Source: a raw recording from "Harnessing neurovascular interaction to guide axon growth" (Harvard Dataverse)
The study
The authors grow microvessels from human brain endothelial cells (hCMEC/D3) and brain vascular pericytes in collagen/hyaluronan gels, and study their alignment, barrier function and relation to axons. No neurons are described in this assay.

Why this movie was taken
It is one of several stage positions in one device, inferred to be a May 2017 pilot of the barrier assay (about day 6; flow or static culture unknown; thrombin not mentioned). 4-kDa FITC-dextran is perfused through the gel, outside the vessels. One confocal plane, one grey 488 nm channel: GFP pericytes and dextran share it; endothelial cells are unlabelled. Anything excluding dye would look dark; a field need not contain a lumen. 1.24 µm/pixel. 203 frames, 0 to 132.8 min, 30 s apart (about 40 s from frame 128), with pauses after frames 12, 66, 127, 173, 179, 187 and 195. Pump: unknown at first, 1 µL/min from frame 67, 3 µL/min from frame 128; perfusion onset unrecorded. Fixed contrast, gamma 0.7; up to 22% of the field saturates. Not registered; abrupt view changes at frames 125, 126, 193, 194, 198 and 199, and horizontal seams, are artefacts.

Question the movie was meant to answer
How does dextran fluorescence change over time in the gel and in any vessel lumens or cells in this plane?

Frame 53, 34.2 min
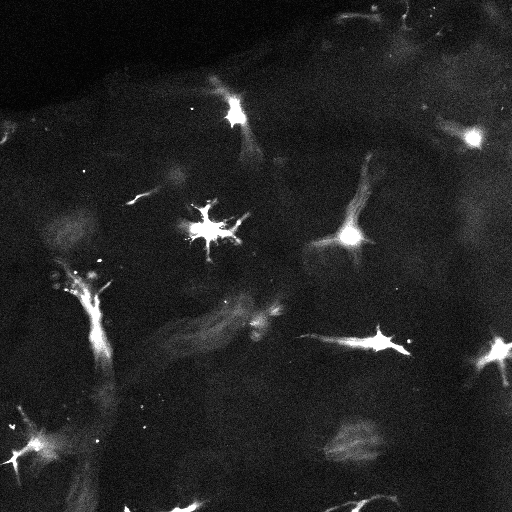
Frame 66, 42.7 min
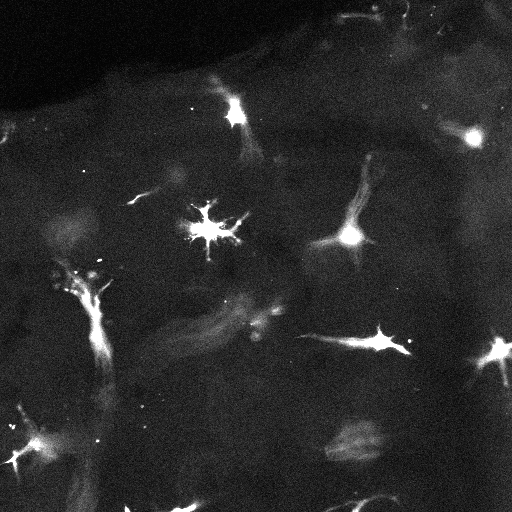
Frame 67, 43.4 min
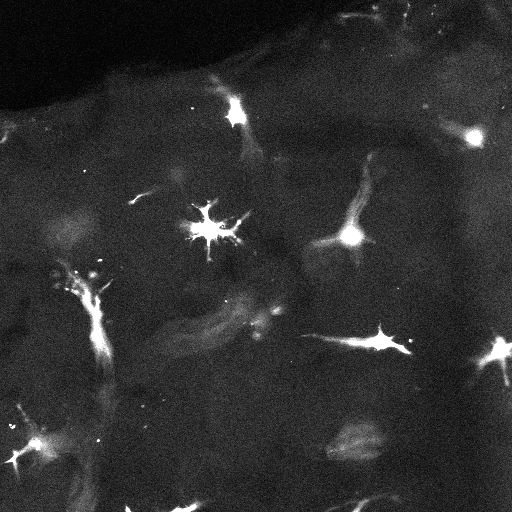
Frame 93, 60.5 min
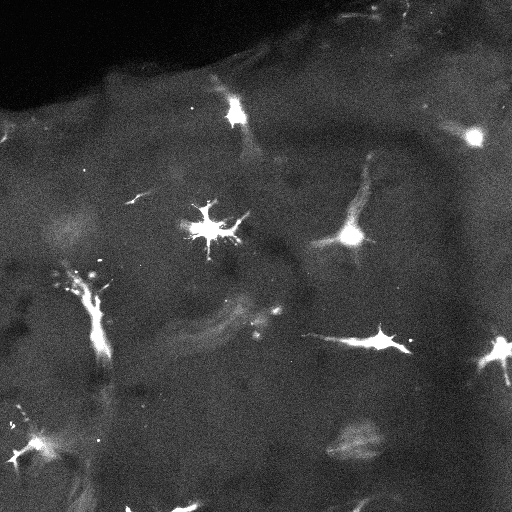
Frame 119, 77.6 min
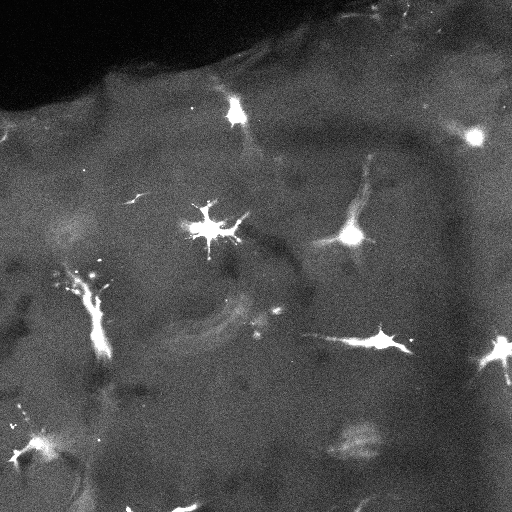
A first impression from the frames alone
Curved string of dextran-excluding bodies touching a pericyte arm: a candidate unlabelled endothelial cord. As dextran loads the gel, a curved strand stays darker than its surroundings and by the end reads as several elongated bodies in line. It begins where the pericyte arm ends and does not visibly fill for over an hour. Endothelial cells join end to end before lumens form, so an early cord with a pericyte at its tip is plausible. Intact cells exclude dextran without any vessel barrier, and no lumen is resolved.

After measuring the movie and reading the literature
A chain of dark cells beside a pericyte
As green dye soaked into the gel, one curved chain of unlabelled, dye-excluding bodies showed up as a shadow near a pericyte; it is probably a few endothelial cells, but their identity, whether they are joined, and any link to the pericyte are untested.

Three things the cord idea needs cannot be tested here: an endothelial marker, depth, and real contact with the pericyte. What follows is one strand in one movie.

The strand is real. Its parts become darker than their flanks from frames 36-48, and the outline is readable from about frame 67. It runs about 120 um: a bead near the star pericyte's arm, a spindle, a thin neck and a rounded cluster. Averaging did not make it: in single frames 161 and 185 the bridges measure 0.69-0.70 and 0.78, as in the averages. A single plane can still merge cells at different depths. Blur from neighbours does not explain the mid-neck (0.80 seen, 0.92-0.97 predicted) but nearly explains the link to the cluster (0.79 v 0.82 with the broadest profile), which also separates at stricter thresholds. Against the cord, 15 of 251 other neighbouring pairs have bridges at least as dark as spindle-cluster.

The inside signal separates exclusion from filling. Spindle and cluster follow the outside dye at once at a fixed fraction, with zero uptake, as 2 of 3 isolated bodies do. The fit recovers filling injected at 0.002-0.019 per minute. Bead and neck, the other 2 of 4 parts, fit a small uptake of 0.005-0.006 per minute that survives a change of flank and removal of late, saturating frames. Focus drifts in this movie, but I cannot tell drift from slow uptake. So non-filling is secure for half the strand.

The plainest reading is a few intact unlabelled cells. The Methods seed endothelial cells at five times the pericyte density, so endothelial identity is likely but inferred. Joined cells and cells overlapping in depth are about equally likely. No lumen is resolved; a very tight one is not excluded.

The pericyte at the tip is not supported. The gap is 3.5-9 um by threshold. The same shape at random lies as near GFP in a third of placements. Among 192 dark bodies in six movies, 4.2% lie within 6 um of GFP against 6.1% expected; at 10 um there is a weak excess, 15.1% against 11.1%, highest in this field, where only 22 bodies count.

Dark bodies occur in 5 of 5 other movies, a clear comparable strand in 1 (permeability1_field02), candidates in 2.

The nearest paper opened is the source itself, which reports multicellular structures, lumens and dextran exclusion. Dextran outlining unlabelled cells is established (PMC8341626), as is pericyte recruitment to tubes (PMC3877341). Nothing new remains beyond one more example.

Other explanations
1) Separate cells overlapping in a thick optical slice (35%). For: cluster separates at 0.75; near-gap 0.97; parts change contrast independently; with the broadest isolated-body profile, blur predicts 0.82 at the gap against 0.79 seen, so the cluster link is barely beyond blur. Against: mid-neck is 0.80, where the two usable blur profiles predict 0.92 and 0.97 (the third gave an invalid 1.12 and is not used).
2) GFP-negative or weak pericyte(s) with a long process (12%). For: spindle-plus-process shape. Against: 5:1 endothelial seeding; before dye only faint puncta, interior 5.2 v surround 4.3 (spindle), 8.0 v 6.2 (neck), slightly in favour of some GFP but within out-of-focus haze.
3) Sealed lumen (8%). For: widths 9-25 um include the paper's 12-13 um; a tight lumen also looks dark. Against: uneven beaded outline, no wall; the paper's ~1e-7 cm/s with a 12.5 um lumen implies about 0.019 per min (my calculation), not seen in any of the 4 parts (0-0.006). A much tighter lumen is not excluded.
4) Gel fold, tunnel or overlying shadow (under 5%). For: a broad shadow band and edge folds lie in the same field. Against: compact cell-sized bodies.
5) Specific pericyte contact: not supported. The same shape placed at random lies within 6 um of GFP in 33% of 60 placements. Pooled n=192 bodies, six movies: 4.2% v 6.1% expected at 6 um; 15.1% v 11.1% (SD 2.2) at 10 um, a weak excess. This field alone is above expectation (0.14 v 0.09; 0.32 v 0.15; n=22), too few to lean on.

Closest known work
Nearest: PMC6379421 (source, opened): same cells, gel and 4-kDa dextran; multicellular structures and dye-excluding lumened vessels; differs in being stained and lumened. Left as new: only one further unstained example in this pilot field. PMC8341626 (opened, passages): interstitial fluorescent dextran outlines unlabelled cells as dark bodies for over two hours; same optical principle, mouse tissue, two-photon. PMC10902105 (opened, passages): review of shadow imaging, including cultures and organoids; neural samples. PMC3877341 (opened, passages): human endothelial cells with labelled brain pericytes (4:1) in 3D fibrin, filmed over days, pericytes recruited to tubes; both cell types labelled. PMC9441561 (opened, passages): review, pericytes migrate along and sometimes between tubes. PMC11219904, PMC10721650, PMC5725907: search entries only, not opened.

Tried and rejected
Three control paths as proof of a bridge: too few; 251 pairs weaken it to the darkest 6% (spindle-cluster). Only the spindle-cluster pair was picked up automatically in that run, so 0.69 for bead-spindle was compared across runs, not found by the same detector. Pericyte-tip association: random-placement nulls, no excess at 5-6 um; at 10 um 31.6% v 15.6% fell to 15.1% v 11.1% after masking GFP. Slow filling: a constant ratio alone cannot exclude it while dye rises near-exponentially, so dynamic fits with injected controls were used; excluded at or above about 0.002 per min for spindle and cluster, not for bead and neck. Averaging: ruled out as the source of the bridges. The automatic long-object count includes gel-edge and shadow pieces, so it is not a cord count.

